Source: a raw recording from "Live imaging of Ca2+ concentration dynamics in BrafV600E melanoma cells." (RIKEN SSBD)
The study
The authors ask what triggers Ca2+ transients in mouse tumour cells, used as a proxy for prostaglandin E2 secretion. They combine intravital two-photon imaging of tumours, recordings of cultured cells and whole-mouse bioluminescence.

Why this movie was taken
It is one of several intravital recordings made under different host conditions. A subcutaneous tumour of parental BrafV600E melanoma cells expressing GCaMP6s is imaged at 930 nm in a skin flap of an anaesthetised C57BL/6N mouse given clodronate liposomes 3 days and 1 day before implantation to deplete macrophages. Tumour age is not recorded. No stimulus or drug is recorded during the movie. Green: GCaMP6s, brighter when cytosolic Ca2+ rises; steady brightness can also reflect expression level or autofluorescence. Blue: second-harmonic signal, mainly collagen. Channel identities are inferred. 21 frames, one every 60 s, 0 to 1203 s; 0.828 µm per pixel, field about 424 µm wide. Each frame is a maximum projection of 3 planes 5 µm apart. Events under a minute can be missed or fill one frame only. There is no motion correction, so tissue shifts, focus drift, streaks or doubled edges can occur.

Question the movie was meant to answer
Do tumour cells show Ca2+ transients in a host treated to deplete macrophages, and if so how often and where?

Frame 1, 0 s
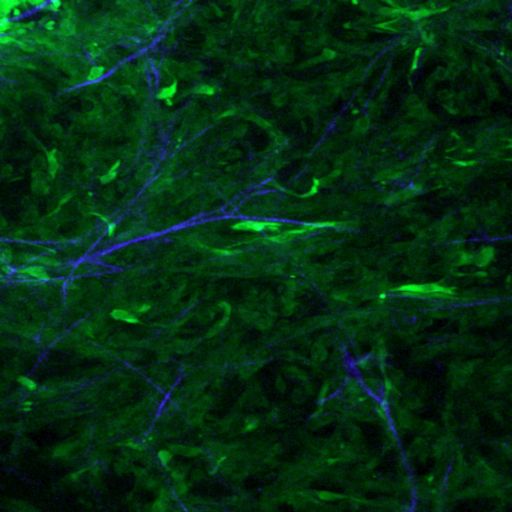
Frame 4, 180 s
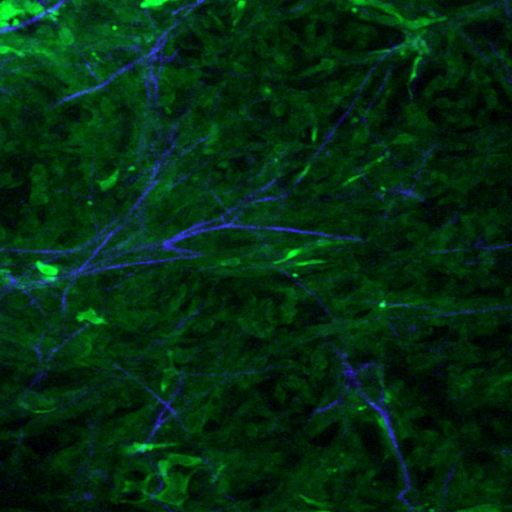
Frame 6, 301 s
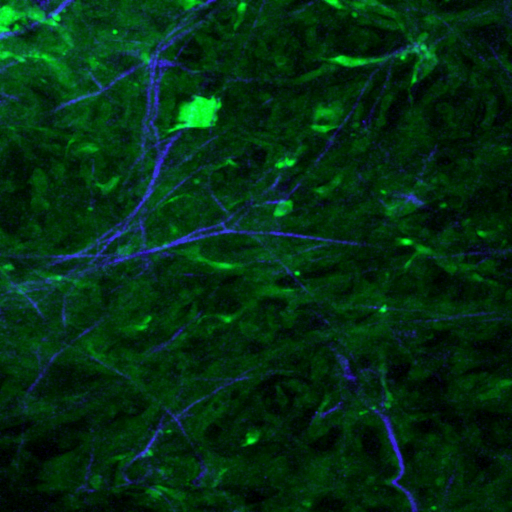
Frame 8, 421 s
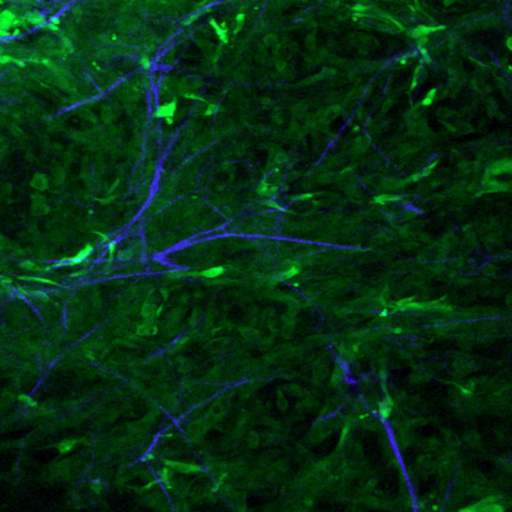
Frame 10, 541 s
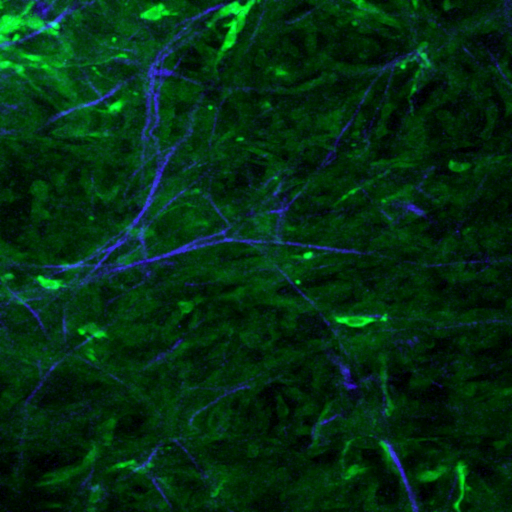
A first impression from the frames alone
Unstimulated melanoma cells behave as slow Ca2+ oscillators, each with its own period. The movie shows the same cells firing again at cell-specific intervals: the spindle cell at 541, 842 and 1143 s (about 5 min), the right-edge group at 241, 602, 902 and 1203 s (5-6 min), the angular cell at 0, 421, 722 and 1083 s (5-7 min), and the lower-edge cell at 241, 722 and 1203 s (8 min twice). The summary's measurements add a shortage of intervals of 3 min or less, like a refractory period. The background speaks only of transients with an unknown trigger. A per-cell clock would suggest an intrinsic pacemaker (inference: IP3-driven store release with slow refilling) rather than random outside triggers, and would make prostaglandin secretion periodic if the proxy holds. Three or four firings per cell at one-minute sampling cannot prove periodicity.

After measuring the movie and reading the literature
Some tumour cells flash calcium at regular intervals
In one mouse melanoma, 22 of 97 flashing tumour cells repeated their calcium flash at least three times in 20 minutes, at far more even intervals than chance would give, but most cells flashed only once or twice and what sets the rhythm was not tested.

What was not tested comes first: nothing in these movies shows whether the rhythm arises inside the cell or under a steady outside signal, and prostaglandin was not measured.

The sightings are real. After correcting a 35 µm drift, the spindle, right-edge and angular cells relight with the same outline at the stated times, 5 to 14 times above baseline. The lower-edge case is a cluster and is weaker.

To avoid hand-picking, I segmented flashing cells without regard to timing. Of 97, 45 fired once, 30 twice and 22 three or more times. In the 22, interval CV was 0.14 against 0.49 after shuffling frames, and still below random events kept 4 min apart (0.32). By eye I accept 16 of the 22 as one cell throughout, and all 16 are regular; six are doubtful. Re-firing is rare for two minutes, most likely at 5-6 min, then less likely.

It repeats clearly in two of five other movies. In an immunodeficient host 45 of 127 cells gave CV 0.26 against 0.57. In a single-plane untreated tumour filmed every 6 s, 10 of 13 strong cells repeated, with gaps more even than chance (p=0.001), so neither projection nor slow sampling made the pattern. Two of the four cells there with three or more events were nevertheless irregular (CV 0.36, 0.42). The second clodronate movie and day 14 are suggestive only, and the other fast movie does not show it: 10 of 13 cells fired once.

'Melanoma cells are oscillators' is too wide. If all flashing cells were sustained oscillators, 99% should have fired three times or more; 16-35% did. Long silences are common (38 of 57 strong cells), though lost focus and missed flashes contribute, and 7 of 19 regular cells had an overdue beat. 'Each with its own period' is a modest effect: swapping intervals between cells gives p=0.12 in this movie, 0.0017 over three movies and 83 cells, and an earlier version was mostly not significant.

The best reading is a minority of cells in a noisy, intermittent oscillatory state. Cultured HEK cells under constant agonist behave similarly, so steady external drive would look the same; random discrete triggers are disfavoured only for the repeaters. Periodic prostaglandin release is inference: in MDCK cells about one transient in ten triggers detectable release. The likely source, Konishi et al. 2021, could not be read. The behaviour is of a known kind; evenly spaced firing in living melanoma is what I did not find in print.

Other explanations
1. Tonic agonist plus refractory cell. For: HEK cells under constant carbachol show refractory spiking, cell-specific mean intervals and an SD/mean slope of 0.231 (opened). Against: nothing here. Test needed: receptor knockout or inhibitor at single-cell level, not available. Likelihood 0.5; it agrees with regular firing and undercuts only 'intrinsic'.

2. Random discrete outside triggers. For: 45 of 97 cells fire once; two 6 s cells are irregular (CV 0.36, 0.42). Against, for repeaters: CV below random placement at 2, 3 and 4 min spacing. 0.1 for repeaters; open for one-off cells.

3. Refractory period alone with flat random re-firing afterwards. Against: the 4 min spacing null fails and the hazard peaks at 5-6 min. But with so few spikes a long refractory time plus strong drive is nearly the same as an oscillator. 0.2.

4. Hand-picked cells. Blind segmentation agrees. 0.05.

5. Motion, projection or aliasing. For: drift; a few spots repeat every 3 frames beside a bright fibre, probably motion. The 3-plane maximum projection can overlay cells at different depths and hide a cell that leaves focus: it could merge cells (row 5) and create false silences. Against as a source of regularity: outlines constant, phases differ between cells, and the effect is present in a single-plane 6 s movie. 0.05.

6. Missed short events at 60 s. Against: strong 6 s traces are flat between spikes. For: two of the four 6 s cells with 3+ events have shorter irregular gaps (54-288 s). 0.1.

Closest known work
Nearest opened: PMC12373179, HEK293 cells under carbachol. Same: refractory plus random part, large cell-to-cell differences in mean interval, SD proportional to mean (slope 0.231), positive correlations. Different: cultured, agonist-driven, intervals of about 1-3 min. Left as new: evenly spaced 4-8 min re-firing by a minority of melanoma cells in living tumours with no stimulus recorded.

PMC10945702 (opened): Ca2+ transients trigger PGE2 discharge in MDCK cells; same indicator, about one transient in ten does so; passages read give frequency, not regularity.

PMC6213908 (opened in passages): review of Ca2+ oscillations in migrating glioblastoma cells, period several tens of seconds; faster, other tumour.

PMC2917103 (not opened, abstract): Ca2+ oscillations as sequences of random spikes; a caution against 'clock'.

Hausmann et al. 2023 on periodic Ca2+ activity in glioblastoma networks is recalled, not tested; searches 21 and 27 did not return it.

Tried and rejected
'All cells oscillate': rejected by the expected count of repeaters. 'Own period' in the main movie alone: not significant with log intervals (p=0.12); raw-interval permutation p 0.04-0.45. Clodronate N2 strict filter: 3 cells, p=0.14 (which then crashed before NOG; rerun as). Day 14: spacing nulls not significant. Figure4D N1: p=0.10-0.15 on 3 intervals. Six of the 22 main-movie repeaters doubtful by eye. Clodronate N2 starts bright and fades (26 events in frame 1); Figure4D N1 starts with a bright block over 10 frames, masked. Saturation at most 0.2% of pixels in the main movie, so amplitudes are lower bounds. Main CV varies 0.12-0.23 with thresholds, always below its null. Cells within a tumour are not independent animals.

